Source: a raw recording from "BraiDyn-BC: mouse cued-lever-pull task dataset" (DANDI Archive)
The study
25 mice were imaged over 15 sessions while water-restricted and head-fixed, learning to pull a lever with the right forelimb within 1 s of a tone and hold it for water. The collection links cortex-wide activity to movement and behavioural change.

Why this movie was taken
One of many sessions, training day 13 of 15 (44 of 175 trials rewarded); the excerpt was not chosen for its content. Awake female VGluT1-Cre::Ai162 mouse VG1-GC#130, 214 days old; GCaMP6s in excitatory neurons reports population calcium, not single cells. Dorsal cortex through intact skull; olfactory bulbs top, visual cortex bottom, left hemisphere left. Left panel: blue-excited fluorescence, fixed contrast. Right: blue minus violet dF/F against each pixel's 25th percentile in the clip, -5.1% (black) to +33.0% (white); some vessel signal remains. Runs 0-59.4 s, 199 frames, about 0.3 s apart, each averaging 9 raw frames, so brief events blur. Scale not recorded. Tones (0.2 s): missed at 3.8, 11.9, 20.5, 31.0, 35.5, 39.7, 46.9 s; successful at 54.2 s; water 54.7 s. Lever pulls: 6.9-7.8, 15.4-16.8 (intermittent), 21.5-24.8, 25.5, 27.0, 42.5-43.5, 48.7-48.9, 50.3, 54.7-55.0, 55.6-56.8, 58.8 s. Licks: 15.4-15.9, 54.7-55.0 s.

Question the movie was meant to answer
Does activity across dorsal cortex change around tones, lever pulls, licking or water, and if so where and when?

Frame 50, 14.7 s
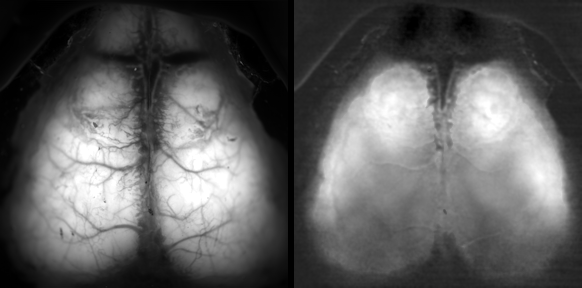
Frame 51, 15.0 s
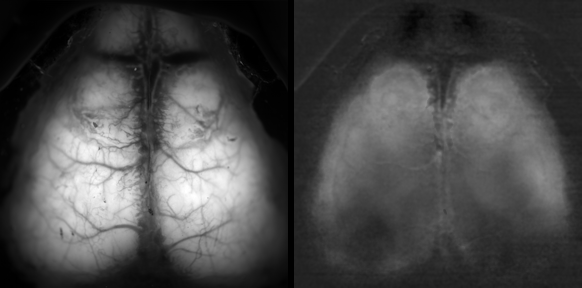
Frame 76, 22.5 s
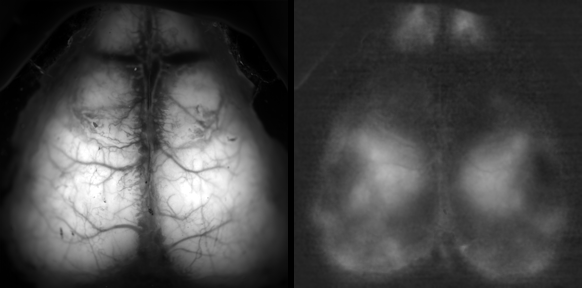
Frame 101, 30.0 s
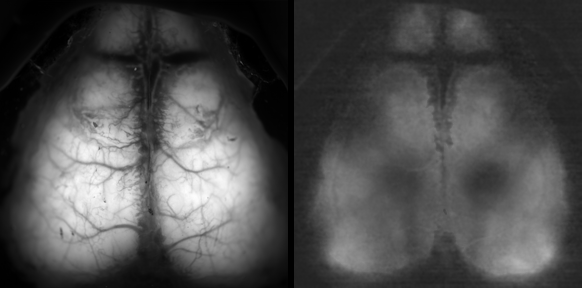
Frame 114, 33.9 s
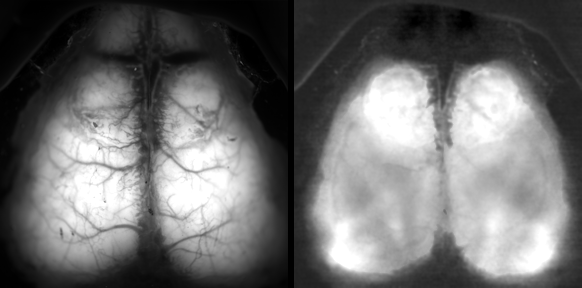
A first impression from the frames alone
A recurring frontolateral burst that spares visual cortex (14.7, 34.8, 51.3 s). Seen and noted: frontal fields jump to about 24-30% with lateral cortex, visual cortex stays low, and the event has largely faded within about 0.6 s. One precedes a lick and pull by 0.7 s, one follows a pull by 0.7-1.0 s, and one has no logged action; very small brain shifts accompany them. Sustained pulls show only moderate or weak frontal activity, so this is not the pull response. Inference: attempted licks or other orofacial acts that miss the sensor, or an aborted action command.

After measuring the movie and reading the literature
Brief frontal cortex bursts without a recorded action
In one minute of one session, a mouse's frontal and side cortex flashed strongly five times with no lick or lever pull starting within half a second, although all eight comparable flashes in two earlier sessions of the same mouse came at the start of licking or pulling.

The test that would decide the cause, scoring the face video, could not be run, and 0.3 s frames cannot measure the true event width. What follows separates what is seen from what is guessed.

Seen: at 14.7, 34.8 and 51.3 s, frontal fields of both hemispheres reach 28-29% with lateral sensory cortex (18-27%), while visual cortex changes by about one point or less [12, 15]. Two further frontal transients, at 33.9 and 38.7 s, do recruit visual cortex, so sparing holds for 3 of 5 [12]. All appear in raw blue fluorescence without saturation, and image shift is at most 0.02 px at the three named bursts [12, 30]; the reported brain shifts are not supported. Averaging nine raw frames blurs the width and lowers the peak, and the percentile baseline sets the zero, but neither would create a frontal map. The one-minute excerpt could have caught an unrepresentative run: three of the five transients fall within 5 s.

The informative comparison is across sessions. In the same mouse on two earlier days, 8 of 8 brief frontal bursts fall within 0.3 s of a lick or pull onset (null 0.17, p=0.0002), with maps correlating up to 0.95 with the main-clip ones [20, 30]. In mouse #117 it is 5 of 7. In the main clip it is 0 of 5, which is no more than chance; frame 50 narrowly misses the 0.5 s window [30]. This links the burst map to action onset in these movies, giving the first reader's idea some support, but weakens 'not the pull response'.

Measurements that cut the other way: most action onsets have no such burst (8 of 30 do on the same mouse's other days, 0 of 8 here), and the main-clip transients decay faster than the same mouse's other bursts (raw ratio 0.29-0.47 against 0.49-0.72, p=0.0016) [30]. Faster decay fits either an action signal with no movement following or an interictal-like discharge. Unaccompanied bursts in mouse #117 decay inconsistently, so decay does not decide it. Comparing only bursts that spare vision leaves 0 of 3 against 4 of 4, a small sample.

Untested: whether the mouse moved its tongue, jaw, whiskers or paw. I put an off-sensor or unexpressed action at about 50%, interictal-like activity known from GCaMP6 lines [17] at about 28%, and low-arousal synchrony at about 17%. The authors state their animals lacked aberrant brief, large activity, but the supporting figure could not be seen [21].

The nearest opened paper is PMC5604087, which describes events of this form; action-related frontal and limb activation is also in print [21, 25, 26]. Only the session difference in one mouse remains as new, and it rests on one minute per session.

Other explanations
1. Interictal-like GCaMP events (PMC5604087), about 28%. Needed test: LFP or 30 Hz event width over whole sessions; could not be run at 0.3 s per frame.
For: brief, large, bilateral, antero-lateral, often sparing visual cortex [17]; 0 of 5 tied to an onset; faster decay [30]; two of five cover the whole cortex [12].
Against: same map locked to action in 8 of 8 same-mouse bursts [20, 30]; dataset authors report no aberrant short-duration, large-amplitude activity (Fig. S2a,b, not viewable) [21]. Neutral: closest genotypes tested were Slc17a7-Cre;Ai95 0/7 and Slc17a7;Camk2a;Ai93 1/5; no Ai162 in the table read [17].
Locking does not strictly exclude an abnormal discharge that triggers movement.
2. Synchronous activity of low arousal or disengagement, about 17%. For: seven of eight tones missed; load-sensor bins at the bursts 0.8, 0.7, 0.7 of session average (metadata). Against: map shared with action-locked bursts. Pupil data were not available.
3. Motion, haemodynamic, display or splice artefact, under 3% [8, 12, 30].
4. Ordinary lever-pull response as a full account, under 5%: weak frontal activity during pulls here [29]. But 'not the pull response' is too broad, since elsewhere these bursts mark pull/lick onset.

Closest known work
Nearest: PMC5604087 (opened): brief, large, bilateral antero-lateral events in GCaMP6 mice that often spare visual cortex. Same form; differs in genotype, in its LFP evidence, and in that 8 of 8 same-mouse bursts here lock to action on other days.
PMC12307678 (opened, source): pull-aligned motor/somatosensory rise with quick MOs recovery; no unaccompanied bursts in the passages read.
PMC9671502 (opened, passages): widefield limb and motor activity before self-initiated lever pulls, licks and paw movements; slow build-up rather than a single brief burst.
PMC8285666 (opened, passages): anticipatory tongue/jaw/whisker movement with broad cortical activation plus localised ALM activity; cue-driven licking.
PMC10255067 (abstract only): premotor neurons around spontaneous licking and forelimb movement.
Left as new: only the session difference, i.e. one map locked to action on two days and unaccompanied in 0-of-5 fashion in one later minute.

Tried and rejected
Motion (<=0.06 px) and violet subtraction (bursts seen in raw blue) [12]; repeated frames (none) [8]. Display clipping: up to 37% of frontal dF/F pixels in main-clip peaks (frame 114) and 64% in one day-12 peak, but the decay difference holds in the unsaturated raw panel [30]. Tone locking: 0 of 6 main-clip peaks [15].
Results that weaken the reading: with the widest window (0.8 s) frame 50 counts as locked (1 of 5), and at the strictest threshold the session difference is non-significant (p=0.14) in one of 24 settings [29]; comparing only visual-sparing bursts leaves 0 of 3 against 4 of 4 [30]; the two unaccompanied bursts in mouse #117 decay inconsistently (0.22 and 0.60), so fast decay is not a reliable mark of unaccompanied bursts [30]; three of the five main-clip transients fall within 5 s (33.9-38.7 s), so they may not be independent.
In [20], frame 117's map used a baseline contaminated by the 33.9 s event, its Fisher value used hand-entered counts, and its decay ratios were hand-entered from clipped data; [29] and [30] replace the latter two. Literature searches found no Ai162 epileptiform paper [19, 27].

